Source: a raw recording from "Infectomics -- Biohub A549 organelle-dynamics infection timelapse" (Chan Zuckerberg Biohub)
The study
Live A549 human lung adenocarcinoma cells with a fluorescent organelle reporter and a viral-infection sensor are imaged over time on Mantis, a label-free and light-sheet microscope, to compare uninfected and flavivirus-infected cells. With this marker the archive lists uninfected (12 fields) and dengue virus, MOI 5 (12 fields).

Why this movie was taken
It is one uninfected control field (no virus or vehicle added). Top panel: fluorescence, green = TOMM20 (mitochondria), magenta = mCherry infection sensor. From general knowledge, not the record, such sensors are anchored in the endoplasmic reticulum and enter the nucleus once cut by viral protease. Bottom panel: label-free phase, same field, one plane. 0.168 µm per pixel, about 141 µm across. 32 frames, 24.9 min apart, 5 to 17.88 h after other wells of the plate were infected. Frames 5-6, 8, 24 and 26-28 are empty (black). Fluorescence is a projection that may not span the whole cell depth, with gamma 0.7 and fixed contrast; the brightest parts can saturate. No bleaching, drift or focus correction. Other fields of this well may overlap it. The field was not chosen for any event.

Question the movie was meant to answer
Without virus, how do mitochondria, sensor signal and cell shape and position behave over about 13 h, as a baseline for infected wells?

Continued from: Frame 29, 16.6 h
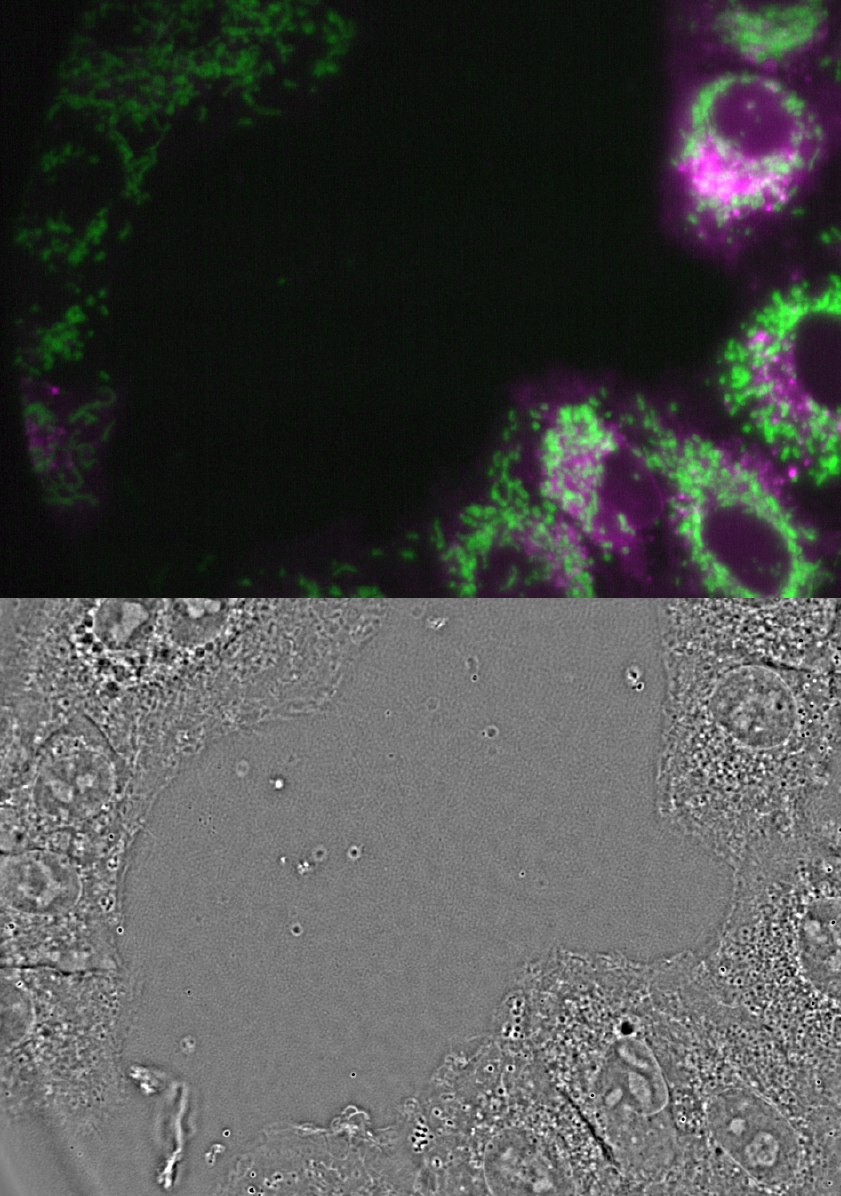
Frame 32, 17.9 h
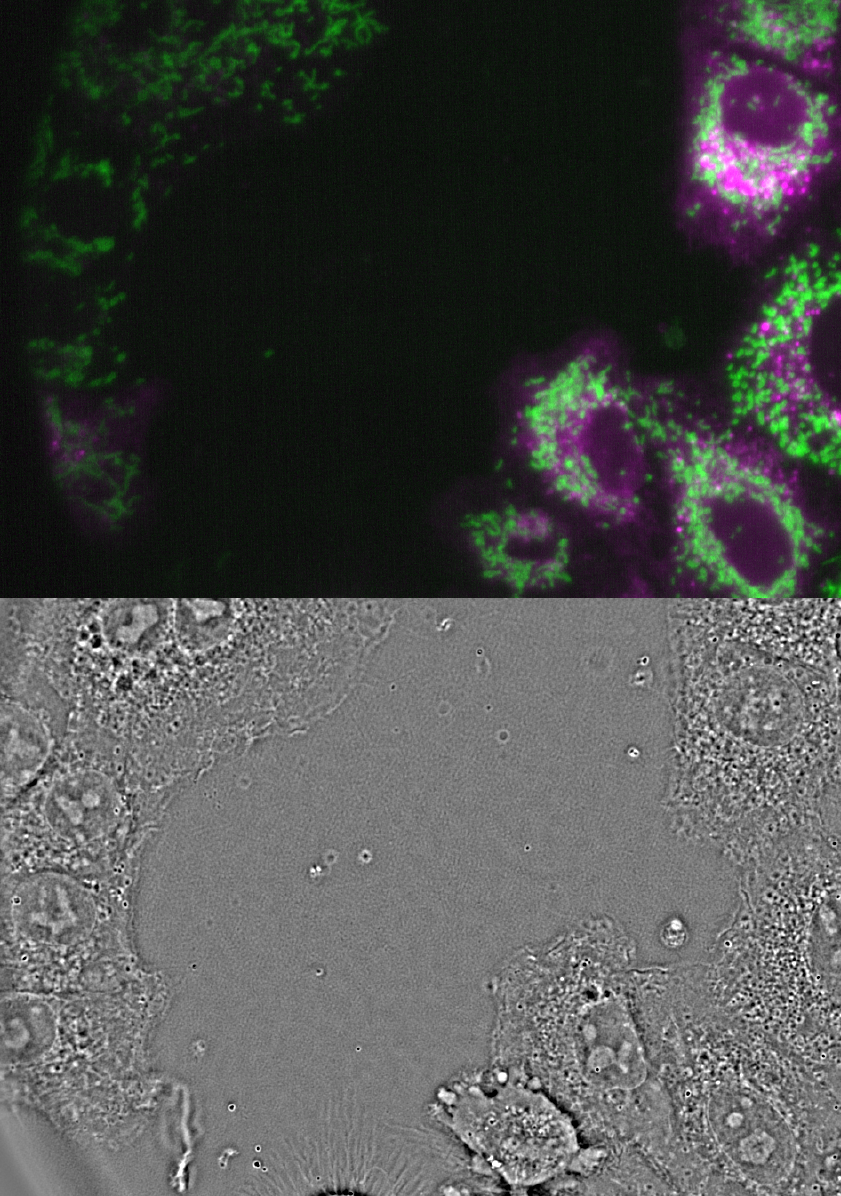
The sheet's lower edge has broken its advance because two cells rounded up in succession, probably entering mitosis. The granule-laden third cell was flat at 17.0 h and a refractile sphere with retraction fibres by 17.5 h. By 17.9 h it is a smaller, blebbing body, its mitochondrial rods ringing a compact region that excludes mCherry, perhaps a re-forming nucleus. That resembles a daughter after cytokinesis; in another uninfected field of this well, a cell likewise went from flat to sphere to two small daughters with ringed mitochondria within about 50 minutes. Here no chromosomes or furrow are visible, and a blebbing dying cell remains possible. The adjacent lamella's owner was still flat at 17.5 h; by 17.9 h only its radial fibres and dark rim show. These repeats make mitosis likelier for the rounding at 12.5 h.

The slender leader kept moving into the open gap. It had already widened sideways by 17.0 h, before its neighbour rounded; its front then pushed about 7 µm ahead by 17.5 h, its nucleus followed by about 8 µm, and mitochondria wrapped the gap-facing side. Much of the vacated substrate still lies bare among retraction fibres. Opposite, the lowest cell extended a ruffled margin about 5 µm. Flat cells show no sustained nuclear mCherry rise, so the uninfected baseline holds.

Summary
Uninfected A549 cells at a sheet edge advanced into bare substrate while reorganising their mitochondria. Advance was uneven and local: ruffles and lamellae, probably actin-driven, extended in the lower cells, and nuclei followed. The middle edge cell stayed taut and concave until 10.8 h; by 11.6 h it had joined its droplet-containing neighbour and begun bulging into the gap. The upper edge cell barely advanced. The narrow leader rounded at 12.5 h, and a slender cell reappeared along its track by 13.3 h. It led again at 15.0 h, and its body caught up by 16.6 h. The granule-laden third cell and the next cell along then rounded at 17.5 and 17.9 h. Mitosis is likely in all three but unproven, and the blebbing cell at 17.9 h could be dying. Mitochondria on this side stayed mostly short tubules and rods, shifting between perinuclear rings, polar clusters and forward fans, probably through microtubule transport and cell reshaping. The opposing sheet spread more slowly, and the gap narrowed without closing.

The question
Partly answered. Without virus, mitochondria redistribute within hours but show no lasting collapse or fragmentation (8.3, 11.6, 15.0 h). Sensor level differs strongly between cells, and two upper nuclei already contain mCherry at 5.0 h; the one still in view is no brighter at 17.9 h and stays well below its own perinuclear sensor. Nuclei of flat cells wander roughly 8 to 18 µm, lower fronts advance tens of micrometres, and rounding occurs without infection (12.5, 17.5–17.9 h). Infected wells should therefore be scored by a sustained nuclear rise, relative to the cytoplasm, within one flat cell, as with a similar sensor (PMC9640912), not by one bright nucleus or rounding. In one dengue field of this dataset, bright nuclei are several-fold brighter than their cytoplasm, which no nucleus measured here approaches. Field shifts, focus changes, empty frames and few cells limit this baseline, and this movie alone cannot measure viral effects.

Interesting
1. Nuclear mCherry was nearly the same in the narrow leader before rounding (11.6–12.1 h) and in the slender cell afterwards (14.1–17.9 h), so this rounding left no lasting rise. In one clear division in another field of this well, daughter nuclei were about 40% above the mother's, then partly fell back. Sensor mixing in mitosis could thus give brief false positives. Low confidence, from one division and with changing cell thickness. Test with a chromatin marker, three-dimensional nuclear-to-cytoplasmic ratios and a cleavage-resistant sensor.

2. After the narrow leader rounded, its neighbours spread into the vacated substrate (12.5–13.3 h). Rounding may release local confinement and pass leadership on. The later roundings do not yet support this: much of their ground was still bare at 17.9 h, and the leader had widened before they began. Test by ablating single leaders or blocking mitotic entry, then measuring neighbours' protrusion.

3. Across the gap, paired nuclei ringed by droplets remain together from 8.3 to 17.9 h, suggesting a binucleate cell from failed cytokinesis or fusion. Moderate confidence in the pairing, low in its origin. This sheet also has dimmer, apparently longer mitochondria, perhaps from flatter cells or uneven illumination. Test with membrane, DNA and lipid dyes, longer lineage tracking and volumetric TOMM20 imaging.

